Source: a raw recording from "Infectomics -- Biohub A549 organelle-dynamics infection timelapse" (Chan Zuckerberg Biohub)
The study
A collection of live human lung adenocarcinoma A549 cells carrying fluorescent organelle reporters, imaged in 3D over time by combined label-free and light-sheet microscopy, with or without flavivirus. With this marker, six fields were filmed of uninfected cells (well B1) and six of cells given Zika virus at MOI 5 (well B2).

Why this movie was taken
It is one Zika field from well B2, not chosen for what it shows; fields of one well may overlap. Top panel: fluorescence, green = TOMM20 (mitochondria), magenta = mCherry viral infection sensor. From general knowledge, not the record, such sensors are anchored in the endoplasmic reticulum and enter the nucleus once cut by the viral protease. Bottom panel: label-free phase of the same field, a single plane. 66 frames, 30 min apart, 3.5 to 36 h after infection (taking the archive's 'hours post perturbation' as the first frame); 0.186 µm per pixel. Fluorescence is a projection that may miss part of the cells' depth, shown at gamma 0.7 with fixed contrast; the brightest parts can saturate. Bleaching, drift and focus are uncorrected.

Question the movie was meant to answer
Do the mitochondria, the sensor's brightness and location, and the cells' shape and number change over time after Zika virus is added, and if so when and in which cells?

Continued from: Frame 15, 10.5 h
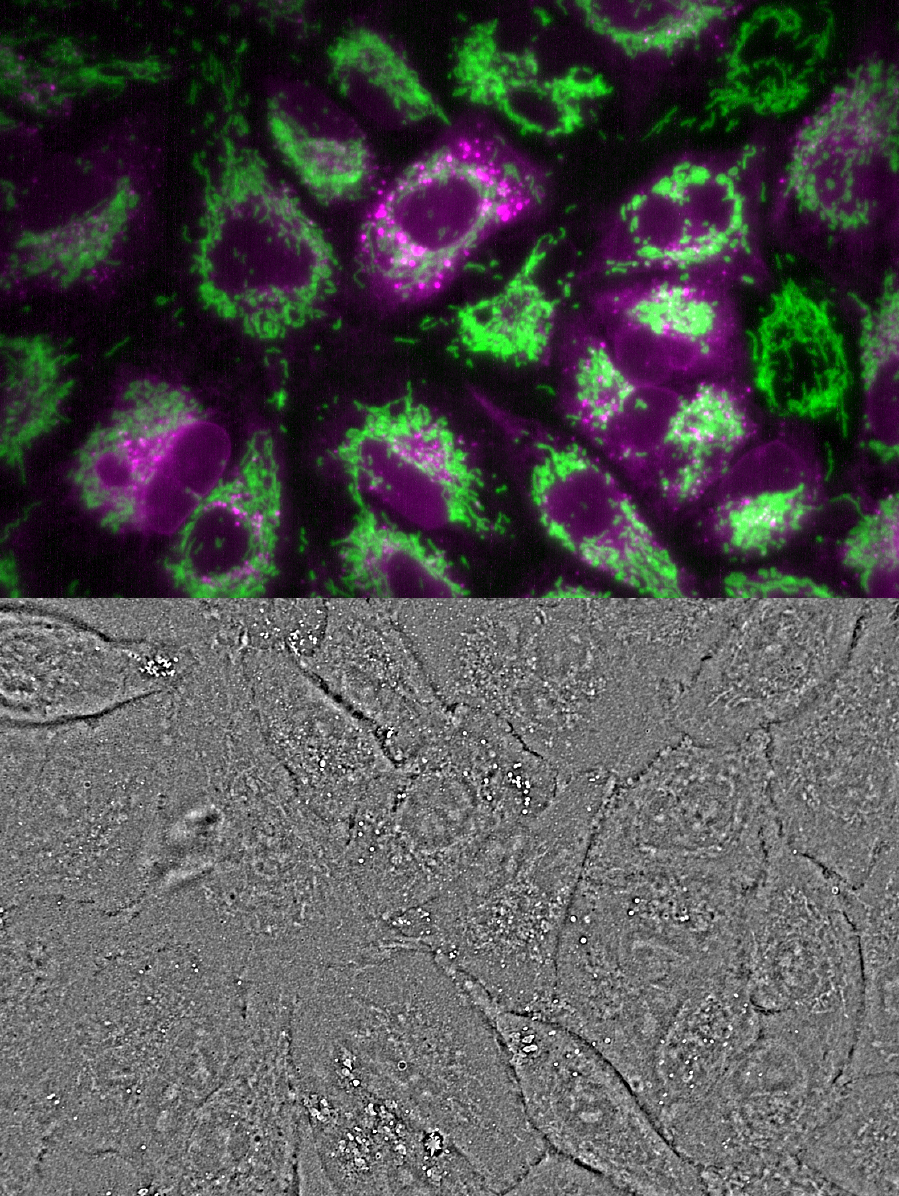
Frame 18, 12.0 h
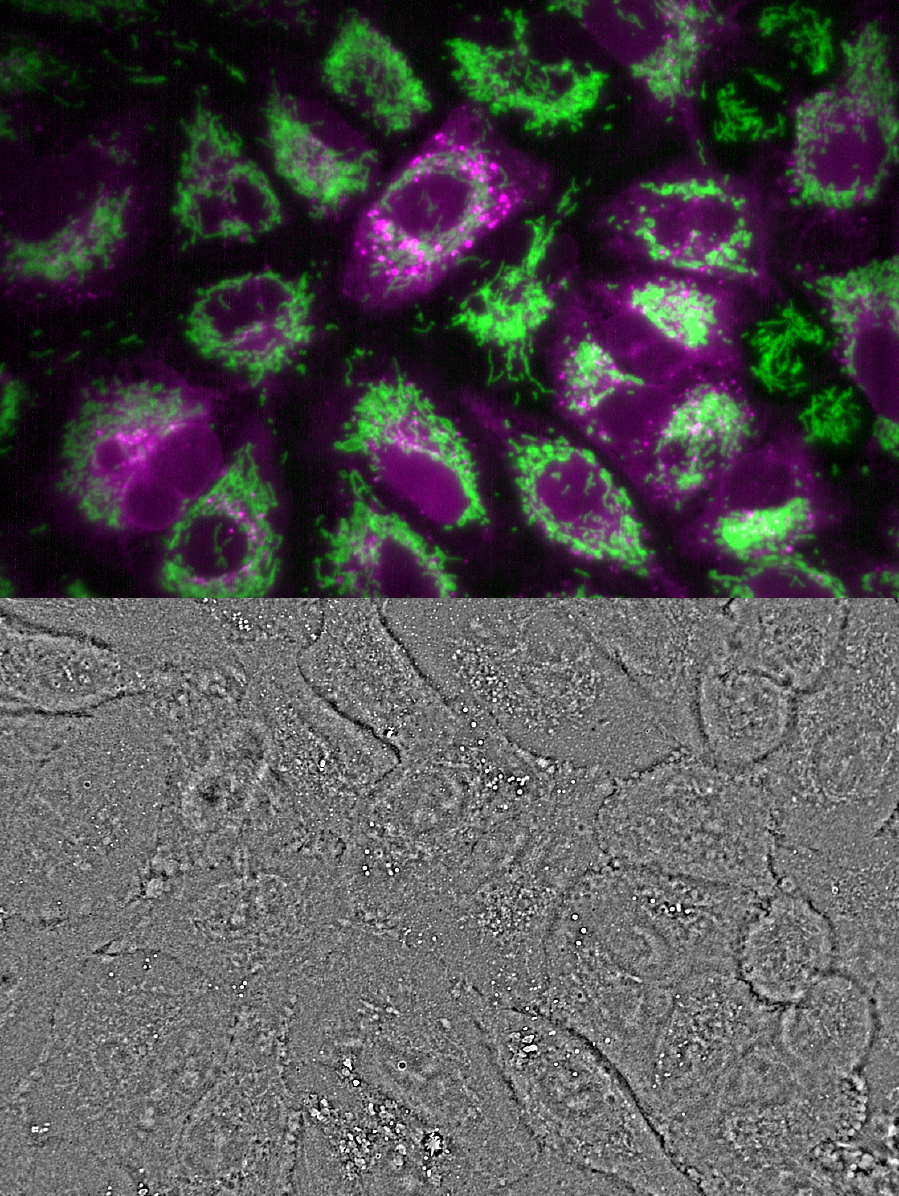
Three cells divide in this interval, so cell-cycle progression continues at 12 h despite added virus. The large flat left-hand cell and the lower sensor-poor cell draw in their margins by 11.0 h, with mitochondria spread across the former nuclear area. Both have split by 11.5 h, as has the upper sensor-poor cell. By 12.0 h the left-hand daughters have flattened, with mitochondria around new nuclei, while the sensor-poor daughters remain compact. All inherit largely tubular mitochondria. The sensor-poor cells' shared timing and phenotype suggest they are sisters that lost the reporter, though this is a guess; their infection state remains unreadable.

In the cluster's upper cell, rounded mitochondria are less prominent by 12.0 h and some rim pieces look longer, which argues against steadily worsening damage.

The flat cell below the vacuolated one now has a smoother, somewhat brighter sensor-filled nucleus. Protease cleavage is possible, but mitochondria have moved off the nucleus, so unmasking or focus could explain it; a sustained rise would be needed.

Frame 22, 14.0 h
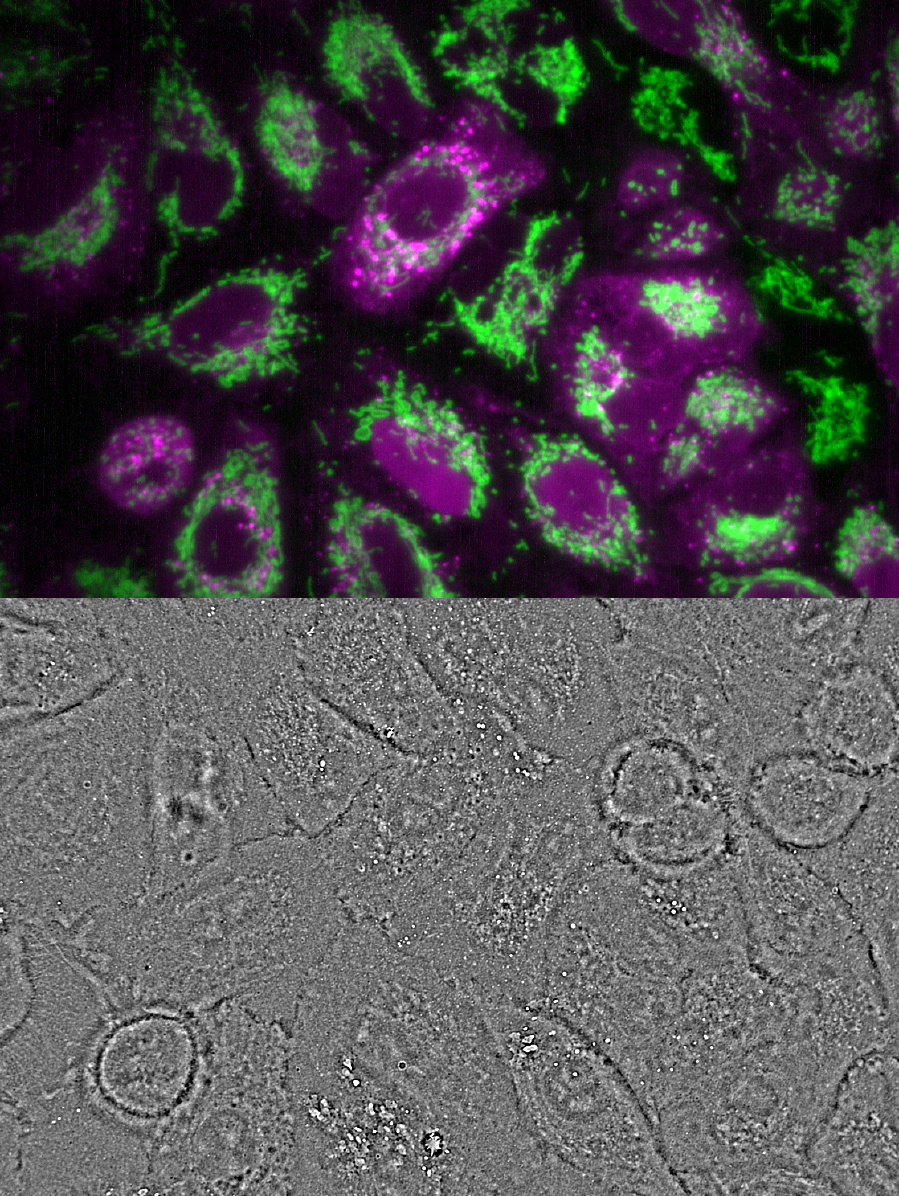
Cells are still entering mitosis at 14 h, so viral exposure has not stopped the cycle across the field. The cluster's upper cell and its upper-right neighbour round up by 13.5 h and each become two compact daughters by 14.0 h. Their mitochondria scatter as short pieces when they round, consistent with the Drp1-driven fission known in mitosis. The upper cell already had short pieces, yet it divided, so that phenotype was not terminal. The bilobed cell also becomes a smooth ball with retraction fibres between 13.5 and 14.0 h; mitosis is likely, but division is not yet visible. The sensor-poor daughters spread with their tubules retained.

The flat cell below the vacuolated one keeps its sensor-filled nucleus throughout, weakening focus flicker as the explanation. The elongated cell beside it also shows a somewhat brighter nucleus, while its rim mitochondria look shorter and rounder. These are the first plausible candidates for protease cleavage, though thinner mitochondrial cover or changing cell height could still contribute.

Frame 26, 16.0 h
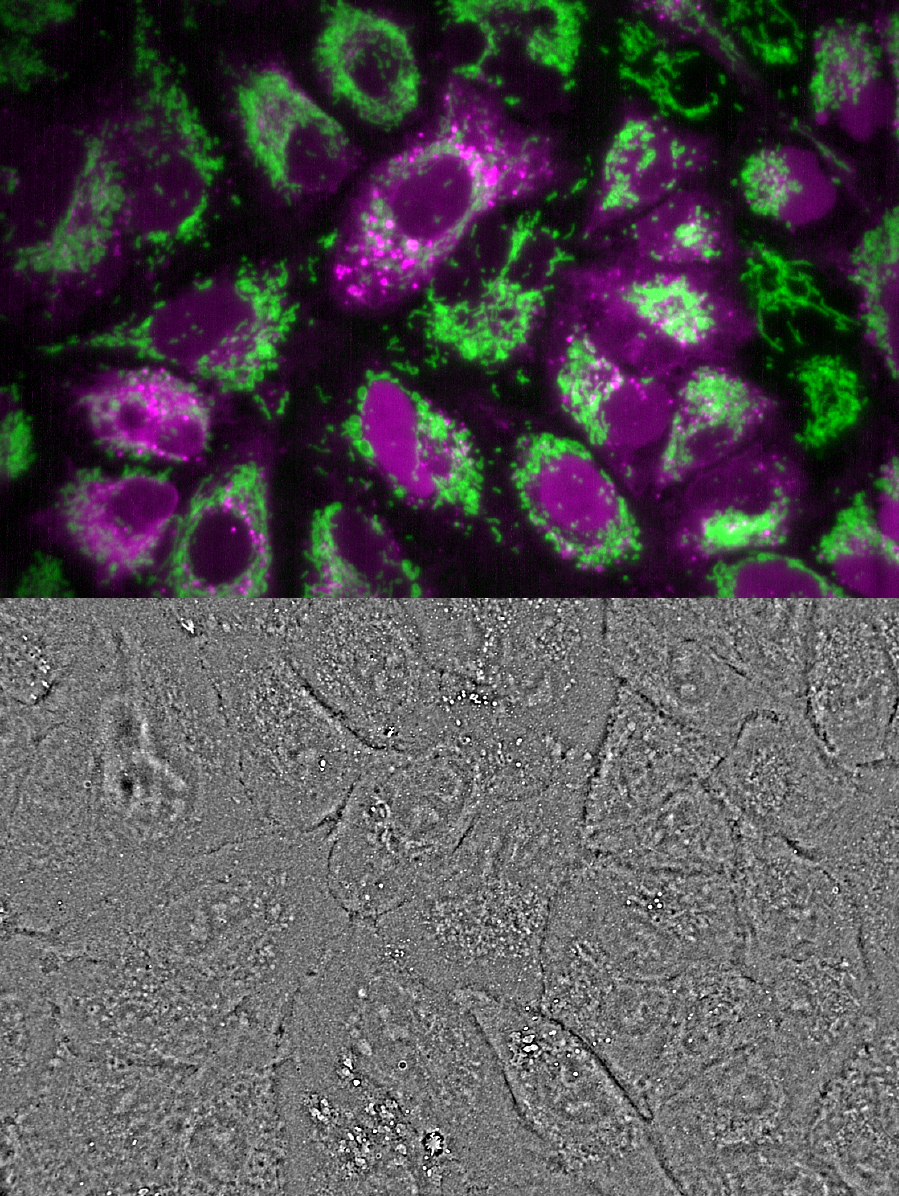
The strongest evidence yet for viral protease is in the flat cell below the vacuolated one. Its nucleus stays smoothly sensor-filled and brightens through 16.0 h, leaving mainly puncta in its cytoplasm. Such sustained accumulation fits cleaved sensor being imported, and unmasking no longer explains it well. The elongated cell beside it follows more weakly. On the far right, one daughter of the cell that divided at 14.0 h shows a smooth, sensor-filled nucleus from 15.0 h with little sensor around it, so cleaved sensor may have been re-imported once its nuclear envelope re-formed.

The brighter cell's mitochondria also change: a few enlarged TOMM20-bounded rings at one nuclear pole become a row of swollen profiles, suggesting swelling or curled tubules. Yet the flat left-hand daughter to its upper left, whose nucleus is barely brighter than at 14.0 h, also gains short, rounded pieces, so fragmentation may be independent of cleavage or come before it is detectable. A sensor-poor daughter keeps long tubules.

The rounded bilobed cell divides between 14.5 and 15.0 h, confirming mitosis, and its daughters flatten by 15.5 h; both inherit sensor and mitochondria. The upper cluster daughters also spread. The vacuolated cell survives, its puncta crowding toward one end.

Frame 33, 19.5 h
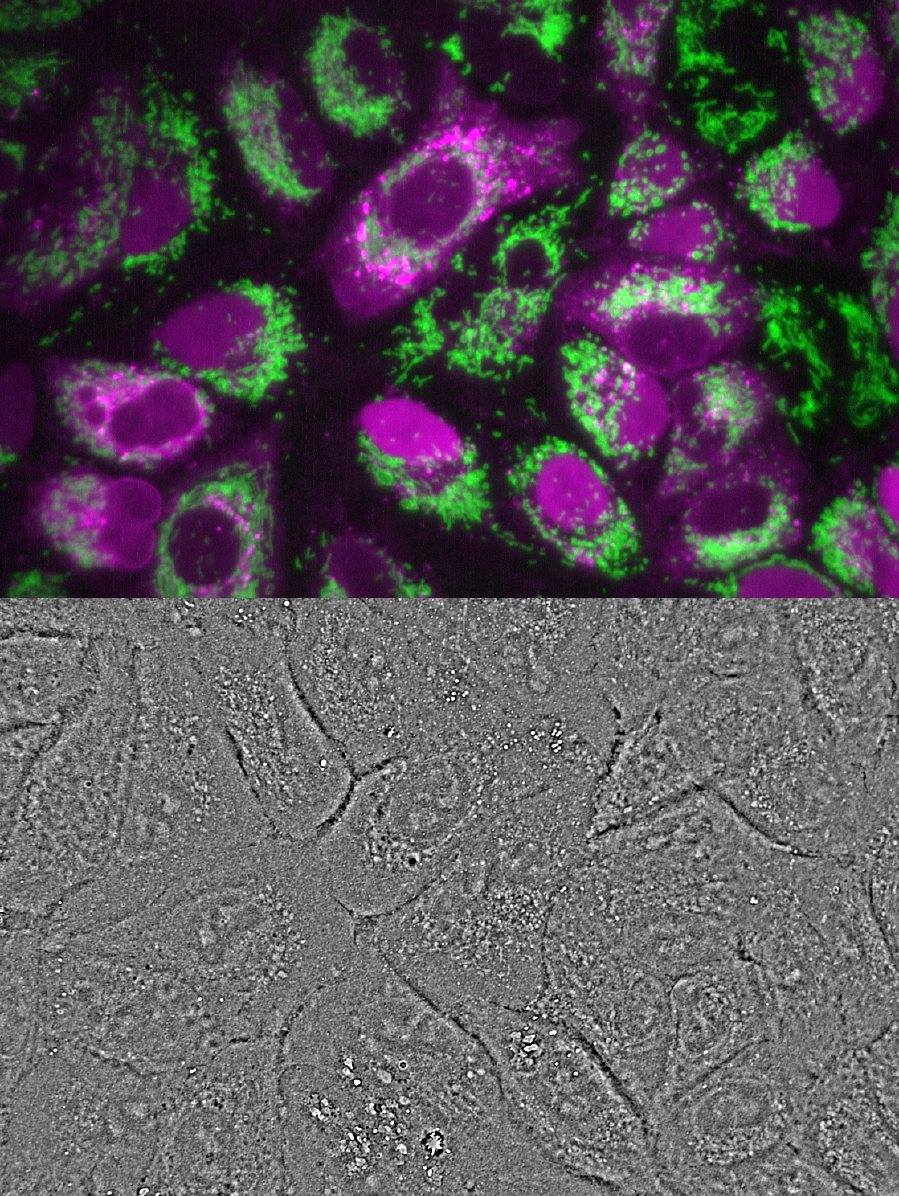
Viral protease activity now appears to be spreading across the field cell by cell, and through sister cells. In the flat cell below the vacuolated one, the nuclear signal rises about a fifth further by 19.5 h, and the elongated cell beside it follows steadily. At least six more nuclei fill: both daughters of the cluster's upper cell from about 17-18 h, both daughters of its upper-right neighbour by 18 h, a lower cluster cell, and a flat left-hand cell by 18.5 h, whose own sister fills faintly. These three sister pairs come from divisions at 11.5 and 14.0 h, so each mother was probably already infected when she divided. Such staggered, sustained rises fit cleaved sensor being imported as each infection matures, and they make unmasking unlikely.

Not every cell responds. The vacuolated cell and a left-hand neighbour keep sensor around dim nuclei, so high expression alone does not fill the nucleus.

Mitochondria in the lower cluster cell break into short, rounded pieces as its nucleus brightens, and those of the elongated cell become more punctate. The sensor-poor daughters keep tubules, but a dim-nucleus cluster cell also has short pieces, so the link to protease remains tentative. No division or death is visible.

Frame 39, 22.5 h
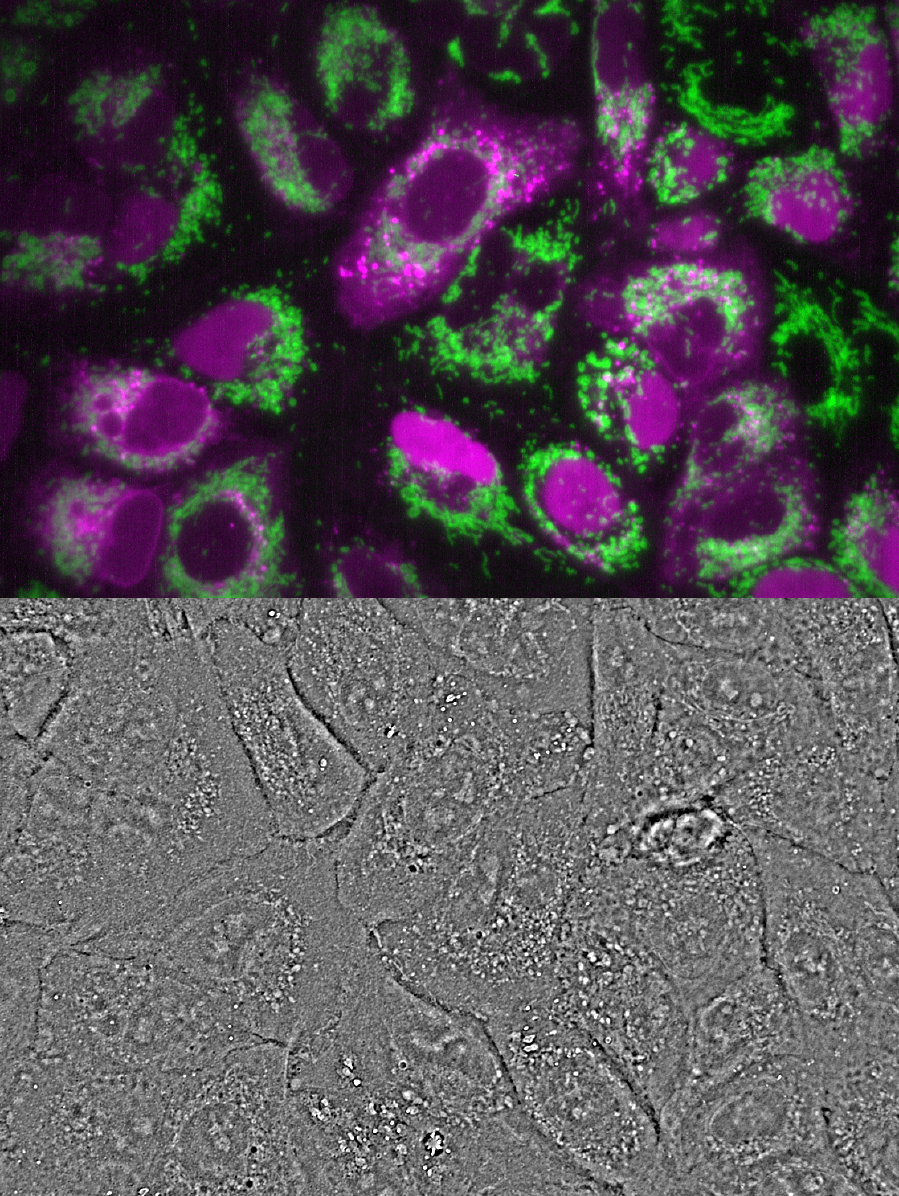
Sensor keeps accumulating in nuclei that were already positive, while infected cells diverge in fate. The brightest nucleus gains about a third more signal between 19.5 and 22.5 h and the lower cluster cell's about a quarter, as expected of continuing cleavage and import. The two lobed daughters of the former bilobed cell do not join them: sensor stays brighter around their nuclei than inside and rims the envelope. The large vacuolated cell's nucleus also stays dim.

In the lower cluster cell, mitochondria progress from short pieces to large, rounded bodies beside the sensor-filled nucleus, probably swelling or collapse of fragments. The elongated cell's also thicken, whereas sensor-poor cells keep long tubules, strengthening the association with protease but not proving cause.

The small upper cluster cell's nucleus shrinks, few mitochondria remain around it, and by 22.5 h its body is refractile and crumpled. Early death is plausible; mitosis is less likely because sensor remains confined to a compact nucleus. Division still continues elsewhere: a dim-nucleus left-hand cell splits at 20.0 h, and its daughters flatten.

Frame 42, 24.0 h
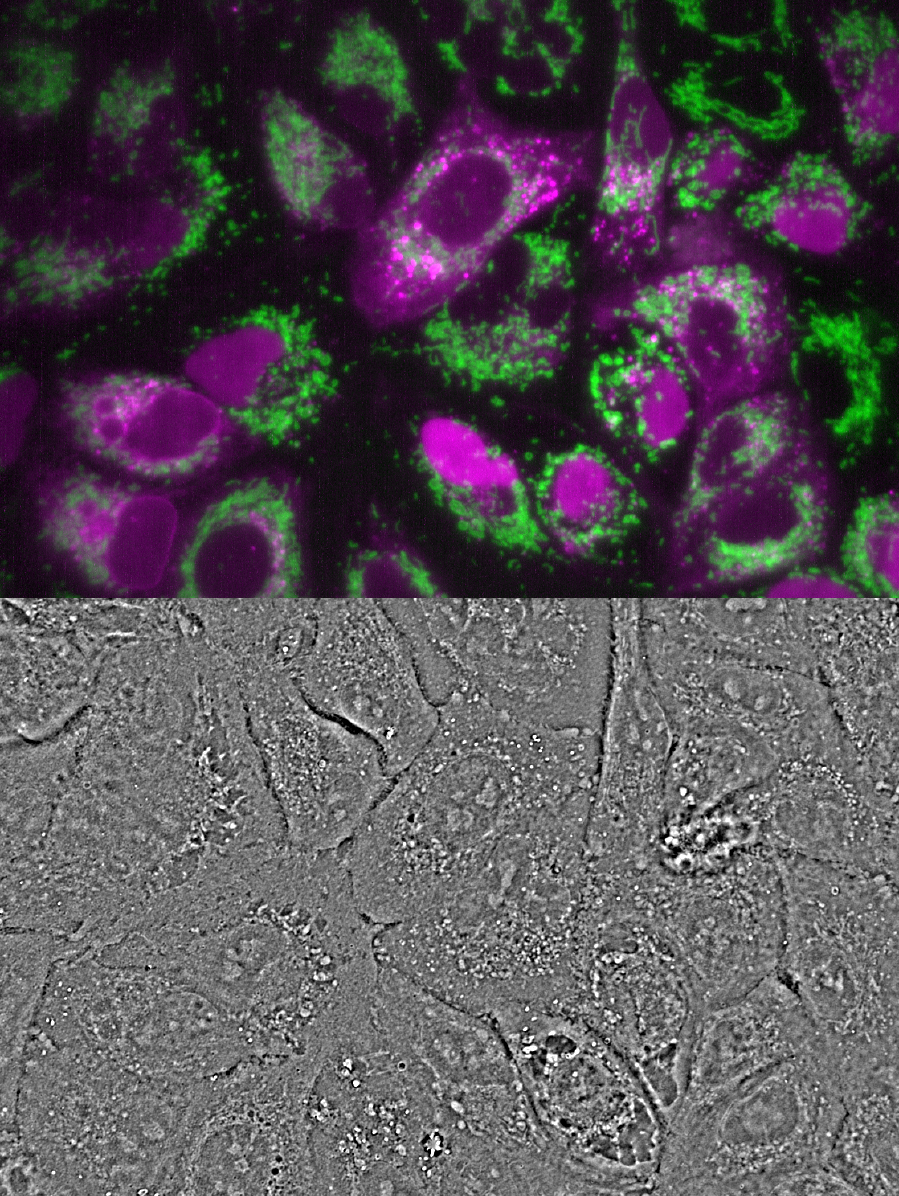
Protease-positive cells are now failing one after another. The small upper cluster cell dies, as suspected: by 23.0 h its compact nucleus becomes irregular, with small sensor-bearing fragments beside it, and by 24.0 h only a faint sensor haze overlies crumpled debris. Fragmentation suggests apoptosis, and the later fading suggests leakage through ruptured membranes, though a remnant lifting out of focus could also dim.

The elongated cell follows a different course. By 23.0 h its cytoplasm coarsens, its mitochondria separate into dots and its sensor-filled nucleus starts to shrink; by 23.5 h large vacuoles occupy both ends. In other cells Zika can swell ER into such vacuoles in a paraptosis-like death, so that is my guess here. Its nucleus still retains sensor, so it has probably not ruptured.

The brightest cell and the lower cluster cell keep swollen, ring-like mitochondria without collapsing, so nuclear sensor level alone does not predict death. The lower cluster cell's dim-nucleus neighbour also gains small rings, while sensor-poor cells keep tubules.

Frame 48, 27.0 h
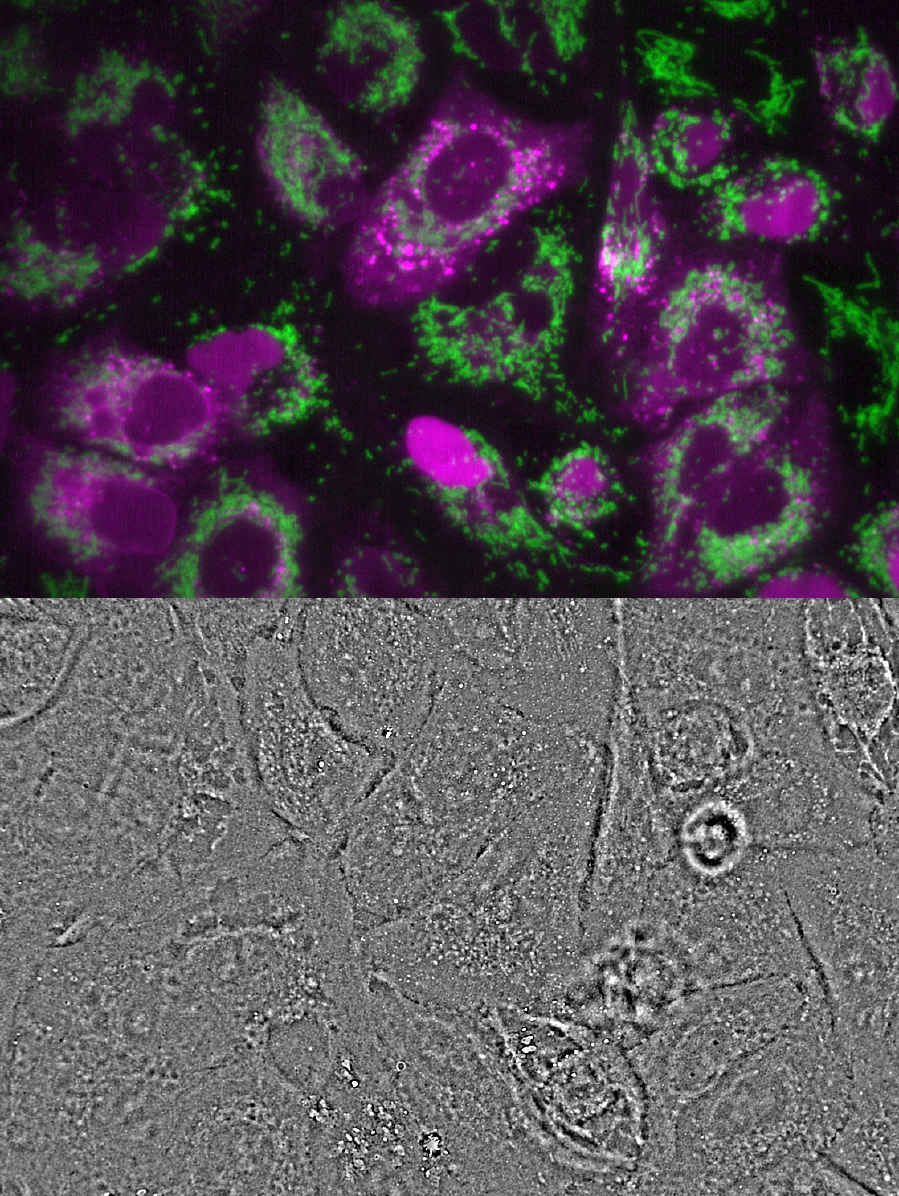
Another protease-positive cell is lost, this time abruptly. The lower cluster cell keeps its sensor-filled nucleus and swollen mitochondria through 26.5 h, but by 27.0 h both signals are gone and crumpled debris marks its place. Rupture could release soluble cleaved sensor, but not TOMM20 anchored in outer membranes, so the remnant probably also detached or lifted out of the imaged depth. Its dim-nucleus neighbour spreads sensor-bearing cytoplasm toward the vacated space.

The elongated cell deteriorates more slowly: its nucleus shrinks further, its mitochondria thin out, and its vacuolated body narrows and wrinkles. Nuclear sensor persists, so complete rupture has probably not occurred. The upper cluster corpse loses its last sensor haze around 25.5 h and becomes a compact refractile ball, supporting leakage.

The far upper-right cell, a sensor-filled sister from the 14.0 h division, opens a clear space at one side from 24.5 h and by 26.0 h has drawn its granular body in around the nucleus. The flat left-hand sisters change only briefly: scalloped clear pockets open along their edges between 24.5 and 26.0 h and mostly close by 27.0 h, so this damage or retraction was reversible. The brightest-nucleus cell survives, and sensor-poor cells retain tubules.

